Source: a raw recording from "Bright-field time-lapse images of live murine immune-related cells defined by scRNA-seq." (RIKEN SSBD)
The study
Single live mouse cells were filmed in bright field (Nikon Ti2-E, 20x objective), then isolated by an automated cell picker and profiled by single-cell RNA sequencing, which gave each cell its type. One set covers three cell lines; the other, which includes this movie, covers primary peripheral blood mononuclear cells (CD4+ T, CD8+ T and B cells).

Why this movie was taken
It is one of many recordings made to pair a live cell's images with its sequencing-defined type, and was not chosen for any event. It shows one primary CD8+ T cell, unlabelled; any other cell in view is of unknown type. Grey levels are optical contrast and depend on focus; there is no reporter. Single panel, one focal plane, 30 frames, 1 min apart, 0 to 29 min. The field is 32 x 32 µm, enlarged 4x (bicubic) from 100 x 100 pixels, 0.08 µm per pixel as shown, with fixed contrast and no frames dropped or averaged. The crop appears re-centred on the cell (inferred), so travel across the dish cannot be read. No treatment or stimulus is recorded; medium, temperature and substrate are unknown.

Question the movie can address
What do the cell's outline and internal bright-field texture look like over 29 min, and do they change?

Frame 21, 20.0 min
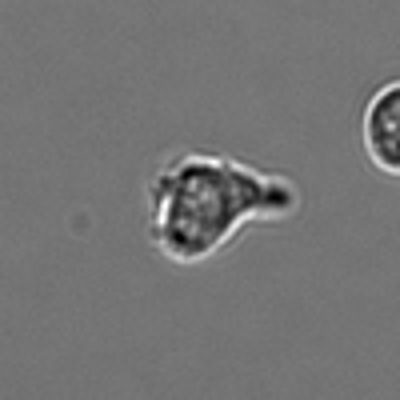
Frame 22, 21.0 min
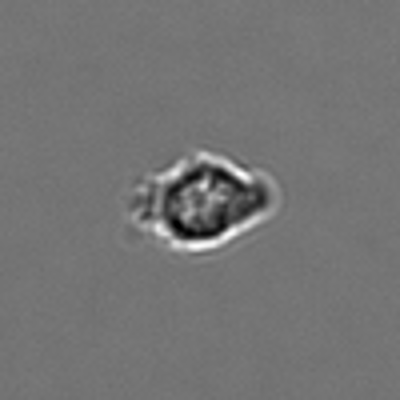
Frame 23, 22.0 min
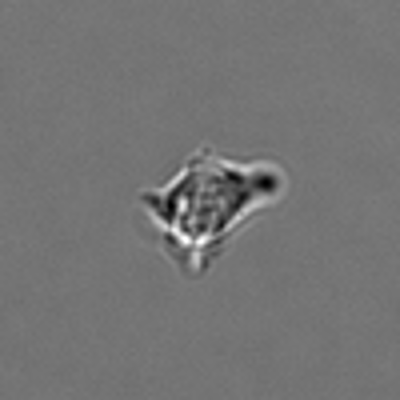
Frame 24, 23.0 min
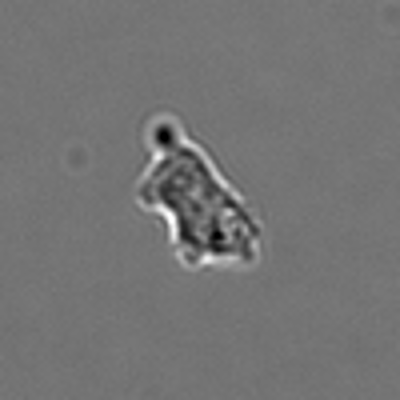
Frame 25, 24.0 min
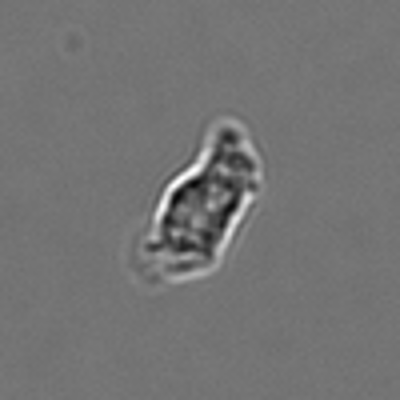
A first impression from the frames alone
Body pivots around a stationary uropod-like knob, then carries the knob away. By my earlier measurements against the fixed background texture, the body moved about 9 µm between 22 and 23 min on a course about 130 degrees from the previous one. The knob stayed within about 1.5 µm. By 24 min the knob had been released and moved with the cell. The course therefore nearly reversed without the front and rear exchanging identity: one rear appears to act as a temporary anchor or hinge. T cells are known to anchor and detach the uropod, but a pivot-type reversal with release inside a minute is worth comparing with ordinary front-led turns. Anchorage to the substrate is inferred.

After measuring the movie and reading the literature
T cell swings past its momentarily still tail
In one minute-long step of one mouse CD8+ T cell, the body moved 9 micrometres on a new course while its tail knob stayed nearly still against the image background; this happened in 1 of 56 scored steps, and whether the tail was attached or the cell was partly drifting could not be told.

The displacement is real, but it is one step. Of 56 scored one-minute steps in three CD8+ T cells with tail knobs, only this one has a nearly still knob: 1 of 22 here, 0 of 34 in two other movies. Between 22 and 23 min the body moved 9.0 um, 130 degrees off its previous course, the knob moved 1.6 um, and the axis joining them swung 92 degrees. In the next minute the knob left with the body, 10.9 and 9.8 um.

Projection and averaging cannot have made this: it is a single focal plane and no frames were averaged. Cropping could have, because the window follows the cell. I therefore registered the background; the peaks are strong, loops close, and faint spots hold their place. What remains open is whether that background marks the dish or the optics.

Three things could not be tested: contact between knob and substrate, drift in that very minute, and what happened between frames. They decide the cause, so the hinge is untested.

Drift matters because round cells here travel steadily without crawling: a B cell went about 230 um in 29 min, and a round neighbour of this cell moved 7.8 um in one minute. The event step lies 2.1 um from that neighbour's vector, which few of this cell's steps do (2 of 29 within 2.2 um). But the vector is three minutes old and the B cell's drift changes by a median 3.8 um over three minutes. After release the cell did not follow the drift; it was 45 degrees and 6.9 um off. That counts against a purely passive swing.

New edges at the bottom at 22 min and the lower right at 23 min suit an ordinary front-led turn with a lagging or held rear, which I now think likeliest, at about 35%. A tail held while drift sweeps the body follows at 30%, and an accidental standstill of a sweeping tail at about 22%; shuffled data give a still knob in 13% of runs, or 5% with a large body step required. Replacement of the knob is about 10%: in this cell the scored knob jumped 22 um two minutes before 22 min, perhaps by replacement.

The record says nothing of migration and no source paper was found. Nearest is PMC8058417, on attached rears and T-cell course under flow; PMC2994845 describes held and released rears. What would be new is only a sharp turn around a held tail, in one cell, and that is not shown.

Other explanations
(1) Tail briefly held while drift sweeps the body round: about 30%. For: the match just stated; the knob-to-body axis goes from 118 deg off the drift direction to 26 deg off. Against: after release the cell does not move with the drift (45 deg and 6.9 um off), contrary to my first draft. The drift estimate is 3 min old, and the B cell's step differs from its own step 3 min earlier by a median 3.8 um, so a 2.1 um match is weak evidence.
(2) Knob sweeps about a loosely attached or floating body, and its zero displacement is accidental: about 22%. For: in the drift frame the body moves (-0.7, +2.0) um and the knob (-3.9, -4.7) um; knobs usually move with the body; shuffled data give a still knob in 13% of runs, or 5% with body step >=7 um, thresholds chosen after the fact. Against: needs a coincidence, and the drift vector is uncertain.
(3) Knob absorbed and another formed close by: about 10%. For: in this same cell the scored knob jumped 22 um and 133 deg about the body in frames 20->21, then 16 um, from a lower-left knob to a right-hand one, with a right-hand corner already visible in frame 20; so replacement inside a minute may occur here. Against: same darkness and place at 22 and 23 min.
(4) Texture belongs to the optics while stage or dish drifts: this would void 'stationary' and overlaps with 2. For: coherent drift in several movies. Against: CD4 cell steps of 0.2 to 1 um on plate 6. The mosaic test was inconclusive.
(5) Registration error: under 2%.

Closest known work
Nearest opened: PMC8058417 (passages), human effector T cells: rear attached with front detached gives downstream orientation under flow, the reverse gives upstream. Same: a held rear can set the course. Differs: controlled flow and known ligands. It also shows T cells swimming near a non-adhesive surface. It cites Valignat 2014 (Nat Commun 5:5213, wind vane uropods), seen only in its reference list.
PMC2994845 (opened at passages): T-cell rears that stay attached when calpain is inhibited, stretch, then release; control uropods are detached and raised. No pivoting reversal in the passages read.
PMC2808253 (opened at passages): a stable uropod sets the migration axis; its loss causes frequent turning. Differs: here the turn seems to keep a rear knob.
Abstracts only: PMC6527389, PMC10651737 (upstream and downstream T-cell migration), PMC5614560 (pseudopods in neutrophil-like cell turns).
Left as new: only a possible turn of over 90 deg around a still rear in one minute, in one cell, with attachment unshown.

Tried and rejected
My first draft ranked passive drift about a tether first and said the freed cell left at drift-like speed; a check showed the direction and vector do not fit, so it was lowered. Automatic debris detection locked onto noise; local centroids at hand-picked positions replaced it. Chain registration for 20->21 was weak (z 12.8); 20->22 with 21->22 gave (-28, -34) px in place of (-26, -34). The knob picker failed in several frames: these were dropped, and frames 19 and 27 set by eye, so steps touching them are less reliable. Cross-plate mosaics and a scan of trial drift velocities did not settle the frame of reference.

